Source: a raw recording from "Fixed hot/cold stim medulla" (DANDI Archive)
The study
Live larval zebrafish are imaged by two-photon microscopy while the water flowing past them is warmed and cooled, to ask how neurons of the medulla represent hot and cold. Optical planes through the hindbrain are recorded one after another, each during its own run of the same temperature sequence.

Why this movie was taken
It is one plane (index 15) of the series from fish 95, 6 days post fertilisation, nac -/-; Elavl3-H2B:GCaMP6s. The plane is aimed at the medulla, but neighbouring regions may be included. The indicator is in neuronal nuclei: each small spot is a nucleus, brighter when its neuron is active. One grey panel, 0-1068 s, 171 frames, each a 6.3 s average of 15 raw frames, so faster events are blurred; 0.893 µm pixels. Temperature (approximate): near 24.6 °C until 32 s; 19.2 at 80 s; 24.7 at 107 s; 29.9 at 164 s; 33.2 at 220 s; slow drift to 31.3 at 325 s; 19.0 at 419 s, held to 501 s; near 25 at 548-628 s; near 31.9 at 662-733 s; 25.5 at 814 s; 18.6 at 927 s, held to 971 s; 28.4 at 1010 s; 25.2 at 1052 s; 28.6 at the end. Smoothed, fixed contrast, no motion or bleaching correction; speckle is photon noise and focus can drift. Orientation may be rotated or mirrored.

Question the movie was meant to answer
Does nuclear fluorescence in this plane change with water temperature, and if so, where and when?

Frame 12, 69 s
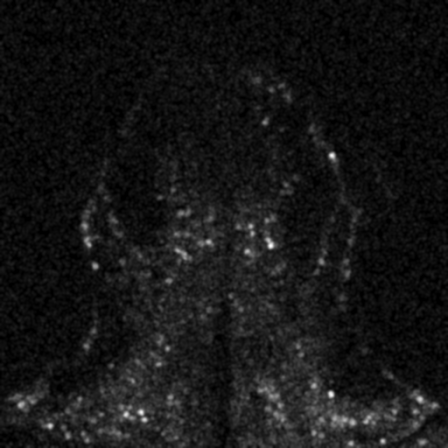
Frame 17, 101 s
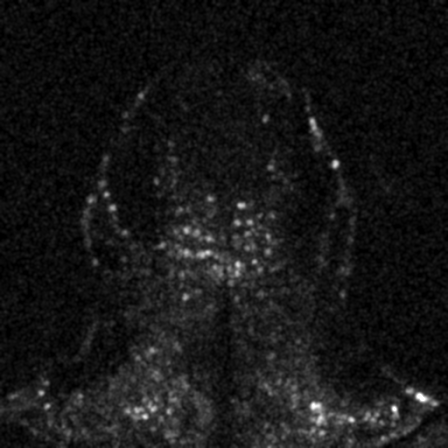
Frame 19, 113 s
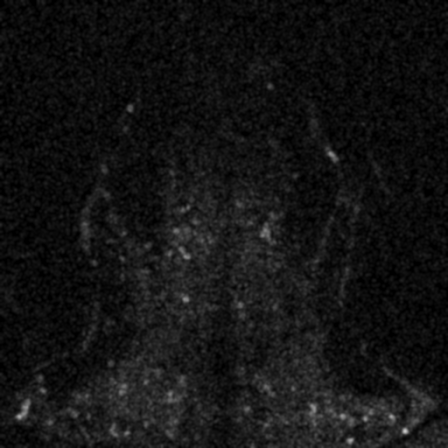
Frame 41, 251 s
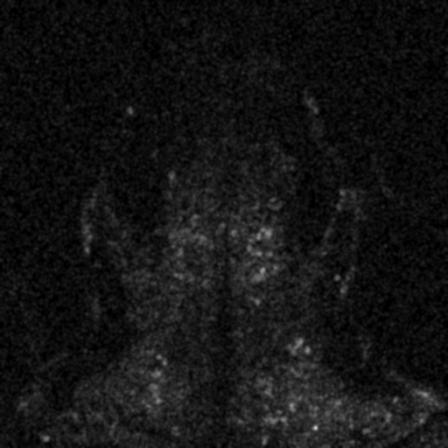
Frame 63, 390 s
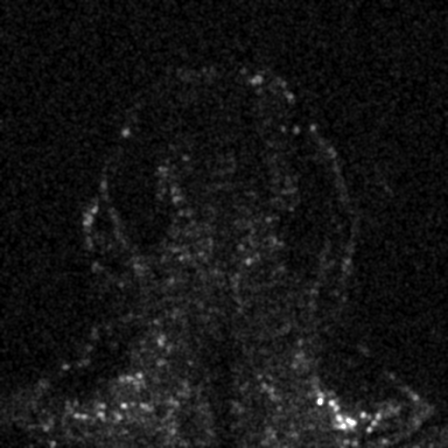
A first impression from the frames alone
The one neuron that held through the second cold may be the same cell in all three cold periods. Seen: the nucleus that stayed at the top of the range to 521 s has a spot at the same position at 57, 69 and 88 s, again from about 427 to 528 s, and again at 974 s. It is not evident in the hot or neutral contact-sheet frames. The notes treated it only as a second-hold cell. It is not clear at 911-942 s, although neighbours are, so its third response is late or depends on depth. Inference: it could be a slowly adapting or thermometer-like cold neuron, which would make it the best single cell to test for a sustained temperature code.

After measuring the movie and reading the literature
One bright spot returns in three cold periods
In one young zebrafish, a single spot in the imaged hindbrain plane lit up in two cold-water periods and probably a third, and stayed dark in warm water at similar focus, but it did not report temperature steadily and may be one cell or two overlapping cells.

Tests that came out against or could not be run come first. The third-period response is not above crowding at 923-954 s. The spot does not follow temperature consistently. Whether it is one nucleus or two is undecided. Firing, cause and the exact plateau cannot be tested with clipped, averaged nuclear calcium.

What survives is cold dependence at one site near (142,410). The mask reads 36-56 in the first period and 50-84 through the second, against 0.7 ± 3.9 in 113 frames above 24.4 °C. Nearby random sites reach 20-30 at the 95th percentile where the target reads 59-84. In the third period only 960-985 s stands out, 69 against 52. So the count is 2 of 3 periods securely, 3 of 3 probably. Positions fall within about 5 px, near one nuclear diameter, which is compatible with one cell but does not prove it.

Focus moves with temperature in this fish, so I compared frames at matching focus: mean 61 below 20.5 °C (32 frames), 7 at 23-25.6 °C (13), 0.2 above 25.6 °C (12). Focus alone cannot make the on/off. It can help the plateau: in the second hold the signal is 52-71 at shallower index and 76-86 at deeper index at the same temperature, while the spot slides 3 px and two sub-footprints hand over. Other nuclei split similarly.

A thermometer is unlikely. At one focus band and 19.5-21 °C the readings are 62, 45-52 and 9-21 in successive periods (1, 2 and 3 frames), and in the third hold the signal drops from 59 to 27 at unchanged focus and temperature. These few frames would also fit a different cell in the third period.

It is not the only holder: 24 to 33 of 91 early-lit spots stay lit late in the second hold. Planes 13 and 12 of the same fish contain 5 and 7 all-cold-period nuclei with a null of zero; the main plane's 2 do not exceed its null maximum of 2, and fish 90 has none.

Presentation: 15-frame averaging and smoothing could merge two nuclei and hide fast events; the fixed ceiling flattens the plateau; a step near 685 s doubles surround and brightens the third period. None creates the two earlier on/off episodes.

The nearest opened paper finds mouse spinal cold neurons that mostly adapt; sustained cool neurons are known in mouse cortex. The record reports no results. What is left is a lead from one fish.

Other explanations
1. Focus only, about 5%. For: focus moves with temperature, and the spot slides as focus moves. Against: focus index explains 20% of variance, and matched warm frames are dark. Focus can still shape the plateau: the fixed mask reads 52-71 at index below 0.06 and 76-86 at 0.06-0.26, all at 18-19.5 °C in the second hold.
2. Two overlapping cold-active nuclei, about 40%. For: factorisation gives two sub-footprints 3.5 px apart that hand over near 460 s; a stretched spot at 967-979 s. Against: most other nuclei tested split by 2-3.5 px too, and free single-Gaussian fits are usually as good. Undecided.
3. Third response from a neighbour, about 30%. For: at 942-954 s the bright object is at (137,411.6) with no local tissue displacement of that size; the target is not above crowding at 923-954 s. Against: at 960-985 s it is, and at 985 s it lies at the earlier sub-footprint.
4. Thermometer, about 6%. For: no decline through the second hold; linear temperature R2 0.60. Against: the period differences and third-hold dip above.
5. Clipping or 685 s gain change, about 2% for on/off. It changes amplitude and background, but two periods precede it and are visible below the ceiling.

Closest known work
Nearest opened: PMC8374708 (passages). Mouse spinal lamina I projection neurons respond to cooling, mean threshold 23 ± 5 °C, and mostly adapt when cold is held. Same: single-cell calcium, cold thresholds, and the adaptation question. Differs: mammal, spinal cord, skin stimulus.
PMC9946826 (opened, passages): mouse cortical cool neurons are transient or sustained; cooling encoded size of change rather than absolute level. Same: sustained cool cells. Differs: cortex, stimuli of about 10 s.
PMC7318612 (opened, passages): axial shifts of several microns distort two-photon signals; the confound met here, in mouse synapses.
PMC9831669, PMC13742151 (search text only): mouse spinal and hindbrain cold circuits.
Left as new: only a cold response lasting more than 80 s at one zebrafish hindbrain site, in one fish; not found in the searches made.

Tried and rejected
Fixed mask with local surround; tracked mask with 40 random control sites, which weakened the third period; lateral registration, explaining 1-2 px; focus index from planes 13 and 12, in unknown microns and partly activity-sensitive; rim-arc brightness, weakly correlated with the spot (r 0.20); one- versus two-Gaussian fits, indecisive; factorisation controls, which split too; fixed-threshold shape in the third period, merged with neighbours. The first population screen used absolute thresholds and was replaced by a normalised one. Onset temperatures without focus matching (22.5, 20.4, 19.0 °C) were replaced by the focus-matched comparison. My earlier statement that most neighbours faded was 67 of 91 at a fixed position; tolerance to shift lowers it to 58 of 91. Not runnable here: unclipped raw data, a focus-matched volume, a structural channel, motor monitoring.

